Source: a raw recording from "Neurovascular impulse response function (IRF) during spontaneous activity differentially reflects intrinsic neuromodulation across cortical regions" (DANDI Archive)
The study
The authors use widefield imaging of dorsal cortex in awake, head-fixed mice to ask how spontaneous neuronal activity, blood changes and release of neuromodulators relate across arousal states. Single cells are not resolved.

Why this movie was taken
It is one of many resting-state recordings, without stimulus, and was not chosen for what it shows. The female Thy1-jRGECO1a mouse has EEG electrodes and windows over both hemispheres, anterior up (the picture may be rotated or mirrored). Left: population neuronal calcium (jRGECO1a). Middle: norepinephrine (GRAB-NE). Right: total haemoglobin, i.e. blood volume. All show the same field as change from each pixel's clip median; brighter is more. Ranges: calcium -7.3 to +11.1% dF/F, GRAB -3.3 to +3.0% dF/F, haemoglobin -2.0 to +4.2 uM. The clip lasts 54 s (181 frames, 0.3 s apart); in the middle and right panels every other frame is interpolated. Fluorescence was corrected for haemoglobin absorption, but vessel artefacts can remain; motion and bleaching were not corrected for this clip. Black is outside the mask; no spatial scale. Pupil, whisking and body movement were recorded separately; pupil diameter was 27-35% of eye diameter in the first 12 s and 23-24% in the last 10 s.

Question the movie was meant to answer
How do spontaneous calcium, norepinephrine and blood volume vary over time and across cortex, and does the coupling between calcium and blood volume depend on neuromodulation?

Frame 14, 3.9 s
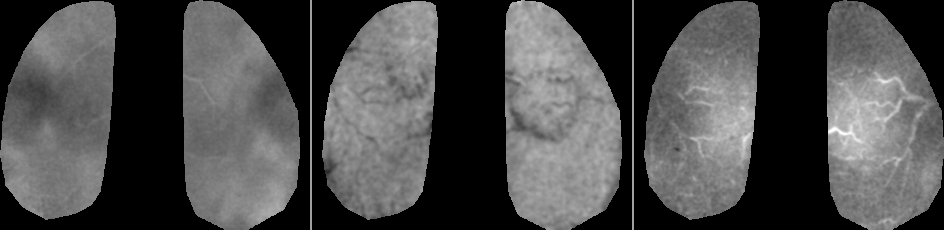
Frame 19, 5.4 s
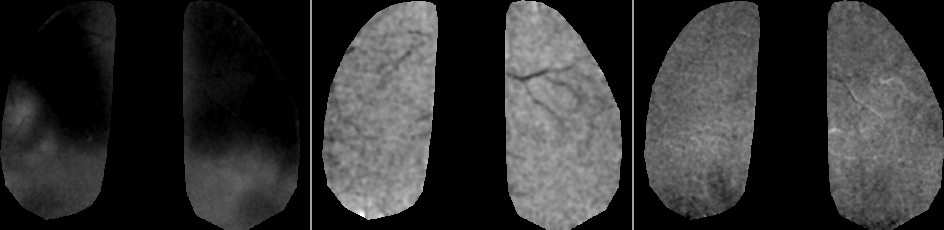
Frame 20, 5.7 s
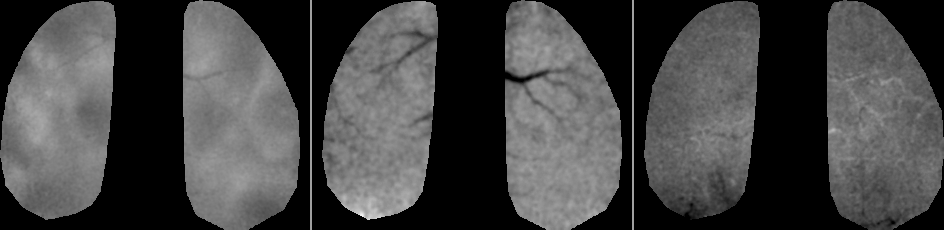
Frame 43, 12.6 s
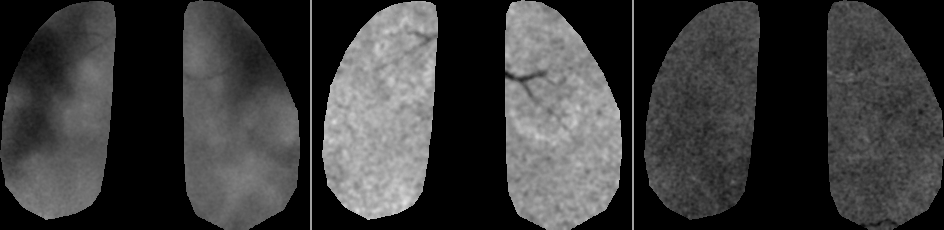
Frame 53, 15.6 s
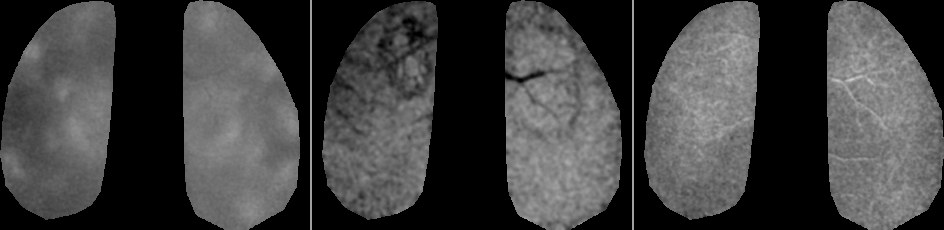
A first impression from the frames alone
The GRAB-NE loss does not scale with local blood gain: a strong medial-central filling gives little tissue loss, while smaller anterior fillings give a deep one. Seen: at 3.0 s medial-central blood volume is among the highest of the clip, yet GRAB-NE there is only darkened along vessels and ring-like outlines, with the tissue between near its median. At 43.2 and 54.0 s more moderate anterolateral filling coincides with GRAB-NE near the bottom of its range. At 49.2 s blood is broadly raised but the GRAB-NE deficit is concentrated anteriorly. A single absorption error proportional to blood would not give this. Inference: either correction error is larger in anterior cortex (sensor brightness, optical path, oxygenation), or norepinephrine really fell there late, or movement-related release at 1.5-3.0 s offset the loss. The first is the most economical.

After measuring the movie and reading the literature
Sensor dimming follows a fixed blood-sensitivity map
In this mouse the norepinephrine sensor darkens much more per unit of added blood at the front of the cortex than in the middle, in a pattern that stays fixed in place and in two recordings; a milder version with a sensor that cannot sense norepinephrine suggests, without proving, that blood distorting the light is the main reason.

Untested first: without uncorrected fluorescence, raw brightness, separate oxy/deoxyhaemoglobin or a mutant sensor in this mouse, the cause of the mismatch is inferred.

The observation is right. At 3.0 s medial tissue has gained over 3 uM haemoglobin with GRAB at -0.4 to 0.0%; at 43.2 s left anterior tissue has gained 0.6 uM and lost 2.4%. But medial tissue had lost 1.7-2.0% at 2.4 s, and GRAB rebounded in 8 of 8 regions in the next 0.6 s while blood barely changed. A fast cortex-wide fluctuation is superimposed, carries most of the variance, and supplies over half of the 43.2 and 54.0 s deficits.

What differs between regions is a blood-linked slope that depends on place and not detectably on time: -1.5 to -1.9% per uM in left anterior cortex, -0.2 to -0.6 in left medial. The map correlates 0.90-0.95 between epochs and 0.95 with this mouse's other run. That run's map plus one number per frame gives R2 0.89; the best uniform slope gives 0.75, and mirrored, flipped or shifted maps no more than 0.74. The anterior slope is steeper than the middle in 9 of 9 hemispheres/windows over 6 movies, and than the posterior in 8 of 9.

Is it optical? For: the norepinephrine-insensitive mutant shows the same front-steep form and loses 1.2% anteriorly against 0.35% mid-cortex at similar blood; anterior coupling is at zero lag in 9 of 9; the map traces vessels and a ring. Against: the mutant contrast is -0.33 against -1.14 here, one mouse without jRGECO1a; some posterior and middle lags are not zero; posterior GRAB follows the pupil (r 0.73). A vein-based motion proxy did not alter slopes, but z-motion is untested. I put incomplete correction at about 70%, motion 15%, regional norepinephrine-vessel coupling 15% (rounded, overlapping).

A late norepinephrine fall is not needed: the anterior residual at 42.6-43.2 s (about -0.6%) is matched or exceeded in 6 of 6 movies, mutant included.

Could processing make it? Median subtraction cannot create a slope. Clipping flattens early medial blood, which works against the finding. Sampling at 0.6 s can alias heartbeat or breathing into the fast cortex-wide steps. The authors' upstream correction is itself the suspected source.

Nearest opened paper: PMC12119086, which already reports heterogeneous haemodynamic contamination and GFP-like widefield GRAB-NE1m responses. PMC11177117 describes the fixed-pathlength correction. The source paper could not be read. The first reader's preferred inference is supported as to a fixed regional error; its cause is not shown.

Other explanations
1) Real late anterior norepinephrine fall as main cause: ~7%. Against: anterior slope did not detectably change late and another run's map predicts most of the deficit. For: anterior-posterior residual -0.56 to -0.64% at 42.6-43.2 s and -0.39 at 54.0 s; but equal or larger minima occur in 6 of 6 movies (-0.68 to -1.03; mutant -0.70).
2) Early movement-related release offset medial loss: ~5% for the regional contrast. Against: medial L slope is shallower still in still bins (-0.02, moving -0.31) while anterior L is steep in both (-1.71, -1.48). For: the rebound at 3.0 s in 8 of 8 ROIs is unexplained by blood; its cause is open.
3) One uniform absorption error: rejected. 12 of 12 held-out halves favour a map; clipping biases against the finding.
4) Motion. Adding a large-vein flip signal as proxy barely changed slopes in 8 of 8 ROIs (anterior L -1.49 to -1.56), but that proxy covers one vein and not z-motion or tilt. For: steps >1.3% in 0.6 s in every movie, including the mutant, and HbT correlates with movement (0.42-0.48 anterior and medial L). ~15% as main cause.
5) Regionally different norepinephrine-vessel coupling, or norepinephrine and blood both following state: ~15%, raised because the mutant is too shallow to account for the size. Against: zero anterior lag, vessel/ring outlines, left-right asymmetry.
The optical explanation (~70%) overlaps with rival 4, since both are artefact; figures are judgements.

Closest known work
PMC12119086 (opened, passages), nearest. Same: haemodynamic occlusion of green fluorescence, heterogeneous over dorsal cortex; widefield GRAB-NE1m responses similar to GFP. Differs: event averages in V1 and ACC; the passages read show no per-pixel residual slope after two-wavelength correction. Left as new: only that, in these clips, a place-fixed residual map carries over between two runs of one mouse.

PMC11177117 (opened, passages). Same: widefield GRAB with 525/625 nm Beer-Lambert correction using known fixed pathlengths; uneven brightness and curved-window depth listed as limits. Differs: GRAB-ACh; no residual map in passages read.

PMC7647397 (abstract only): scattering and depth of widefield signal, not correction residuals.

PMC11134306 (abstract only): cellular-scale norepinephrine heterogeneity in prefrontal cortex; not this artefact.

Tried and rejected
Previous-frame HbT or current/lagged calcium added almost nothing in anterior L (R2 0.51 to 0.52). Map without a cortex-wide term: R2 0.17. Spatial gain on the global term: +0.01. Mirrored, flipped and shifted maps, whole-cortex blood in place of local blood, and a vein-flip motion proxy: all tested, none replaced the local-blood map. Moving v still bins are coarse (2 s). Not testable here: HbO/HbR separately, raw brightness, uncorrected GRAB, z-motion, lags under 0.6 s.

